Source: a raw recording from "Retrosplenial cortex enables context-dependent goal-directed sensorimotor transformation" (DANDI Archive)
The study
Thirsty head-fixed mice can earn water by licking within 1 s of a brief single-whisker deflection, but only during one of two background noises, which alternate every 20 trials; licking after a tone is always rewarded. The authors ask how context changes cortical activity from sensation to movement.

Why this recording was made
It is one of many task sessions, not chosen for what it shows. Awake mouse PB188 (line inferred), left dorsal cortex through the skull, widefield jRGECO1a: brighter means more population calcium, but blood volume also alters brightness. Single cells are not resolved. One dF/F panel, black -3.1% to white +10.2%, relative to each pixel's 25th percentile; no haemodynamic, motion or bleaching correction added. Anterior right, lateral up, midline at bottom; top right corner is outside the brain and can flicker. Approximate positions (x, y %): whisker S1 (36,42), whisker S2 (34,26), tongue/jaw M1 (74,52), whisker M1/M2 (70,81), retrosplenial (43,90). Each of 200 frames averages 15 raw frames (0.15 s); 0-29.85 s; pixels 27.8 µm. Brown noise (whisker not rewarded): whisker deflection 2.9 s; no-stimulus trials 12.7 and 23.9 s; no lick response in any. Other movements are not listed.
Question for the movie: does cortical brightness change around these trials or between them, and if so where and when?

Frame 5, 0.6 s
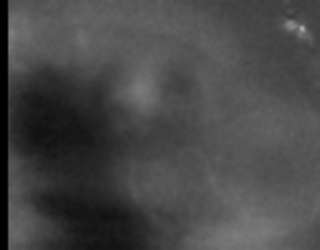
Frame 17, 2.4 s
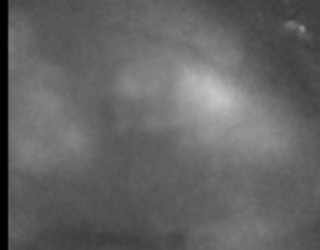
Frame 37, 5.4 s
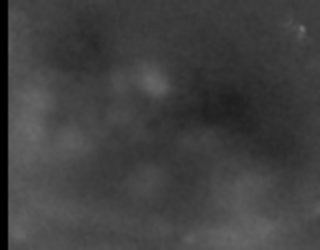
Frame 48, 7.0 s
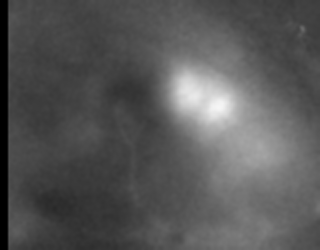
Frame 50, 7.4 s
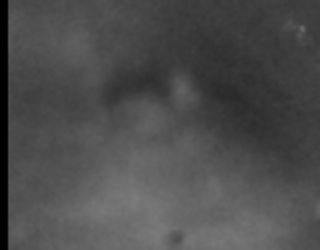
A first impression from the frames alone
The same two-lobed posterior silence recurs three times. Seen: posterior cortex goes low at 0.6-0.8 s, 15.2-16.2 s and 28.1 s. Each time a rounded visual low and a separate or adjoining retrosplenial low occupy similar sites while much somatomotor cortex is spared. In the first two events the retrosplenial lobe recovers or fluctuates while the visual lobe remains low (0.8 s, 16.1 s). The visual low lasts about a second at 15.2-16.4 s and returns abruptly. Inference: this could be a stereotyped area-wide off state, perhaps from thalamic or arousal withdrawal, with visual cortex released last. The gaps are roughly 12-15 s, but three events cannot establish a rhythm. Blood volume may deepen the lows, although the abrupt return and regional border argue against it as sole cause.

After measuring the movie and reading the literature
Visual cortex briefly goes quiet, often with retrosplenial cortex
In one awake mouse the calcium signal in probable visual cortex dropped sharply three times in 30 s, for up to about a second, each time with a dark patch in probable retrosplenial cortex; the cause was not tested, but a known quiet-wake rhythm of these two areas is a plausible one.

The cause was not tested: no electrical recording, pupil or face video was available, and 0.15 s frames cannot resolve a 5 Hz rhythm. What is seen is this. In one awake mouse, probable visual cortex loses calcium signal three times in 30 s (0.45-1.35, 15.0-16.35 and 27.6-28.05 s). Raw brightness there averages -1.93% against a median of 1.14%, while a somatosensory/motor region is unchanged. A dark patch in probable retrosplenial cortex accompanies each event, more often than chance (18 of 21 frames, p=0.028). The first two maps match (r=0.85); the third is no more alike than the top tenth of random pairs. The medial patch flickers, and visual cortex is not always released last.

It repeats in part. Visual lows pass threshold in 2 of 3 other unstimulated calcium movies, and by eye in the third, but the joint visual-retrosplenial pattern exceeds chance only in the two movies of this mouse, 2 of 4 in all. The laser movie was set aside because its lows overlap laser periods. Equally dark, bounded lows occur in somatosensory and motor cortex at other times, so posterior cortex is not special.

A neuronal origin is likely (85%): the borders follow areas while vessels run across the dark lobe, and a tdTomato mouse shows no such lobe. That control is one clip from another mouse, and it did make a 0.95% step in one frame, so speed alone proves little. A crude motion measure was raised during lows in three of four movies, though not in this one. Blood volume may alter depth.

Which neuronal event is open. Fast visual fluctuations grow around the lows in 2 of 4 movies, and under pink noise visual and retrosplenial cortex alternate together from frame to frame. This resembles published 5-Hz bouts pairing these areas and the 3-6 Hz rhythm of waking immobility, whose silent phases resemble down states. But dips cluster at lows in only 1 of 4 movies, the fast correlation between the areas rises near lows in only 1 of 4, and the second event stays low for about 0.75 s. I give the known rhythm 45% and general local off episodes 35%. Ripple-linked deactivation, strongest in retrosplenial cortex, fits less well.

Averaging 15 frames can hide or alias a rhythm but cannot create area-shaped lows. The source passages read do not report them; figures were unavailable. The unbinned 100 Hz recording with face video could decide: a 3-6 Hz ripple within each low supports the known rhythm, flat lows favour off episodes.

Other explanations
1. General local OFF/down episodes in any area, about 35%. For: equally dark bounded lows in somatosensory/motor cortex; sustained event 2. Against: no electrophysiology; does not by itself predict visual-retrosplenial coincidence. 2. Awake ripple-linked deactivation, about 5%. For: published, strongest in retrosplenial cortex. Against: visual lobe is deeper and longer here; ripples not recorded. 3. Blinks, gaze or other visual/behavioural events, about 5%: untested; would not explain somatosensory lows. 4. Blood volume, movement or stray light as sole cause, about 10%. For: no correction; bright vessels near 15 s; the corner-flicker motion proxy was above its median during low frames in 3 of 4 movies (0.166 vs 0.126; 0.274 vs 0.163; 0.401 vs 0.126), though not in the main one (0.099 vs 0.111). Against: area-shaped borders and no such lobe in tdTomato, one clip from a different mouse. 5. Baseline/display: zero is a percentile, so black is below baseline, not proof of silence.

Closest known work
Nearest opened: PMC12894671. Widefield voltage imaging in awake mice; spontaneous 5-Hz V1 bouts, median 0.025/s and 540 ms, with retrosplenial bouts (abstract: spontaneous and evoked; the passages on co-occurrence concern evoked bouts). Same: the area pair, rare, sub-second to second. Differs: voltage and resolved rhythm; here calcium, unresolved rhythm, sustained lows, 3 in one 30 s clip. Left as new: appearance in single-trial task calcium imaging, the sustained low, and similar lows in other areas. PMC6367010 (opened): 3-6 Hz V1 rhythm in waking immobility, non-spiking phases 50-150 ms resembling DOWN states; no retrosplenial map in the passages read. PMC9876570 (opened): awake peri-ripple voltage deactivation strongest in agranular retrosplenial cortex; averages, needs ripples. PMC5444194 and PMC8815448: tried, not in the open collection; known here only as cited. PMC8018737, PMC7758730, PMC12632314: search abstracts only, not opened.

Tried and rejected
Duplicated/spliced frames: none. A 12-15 s rhythm: three clusters cannot establish one. Full stereotypy: event 3 is at about the 90th percentile of random pairs. Fixed release order: not consistent. Fixed lag: frame-to-frame changes correlate best at zero lag in the main movie (0.41). Laser movie as replicate: rejected, its lows at frames 162-173 coincide with the 16-17 s laser just off the left edge and others with earlier laser periods. PB175 brown threshold lows mostly reflect other cortex brightening (raw visual 0.59 vs 0.70 median). Whole-clip residual visual-retrosplenial correlation is weak (0.27, 0.19, -0.03, 0.09) and higher in tdTomato (0.72), so it is not evidence for coupling. Averaging/excerpt: 15-frame averaging can blur and alias a 5-Hz rhythm and smooth transitions but cannot make area-shaped lows; the percentile baseline sets only the zero; clipping hides depth; one 30 s excerpt gives no rate. A first comparison script crashed and was rerun.

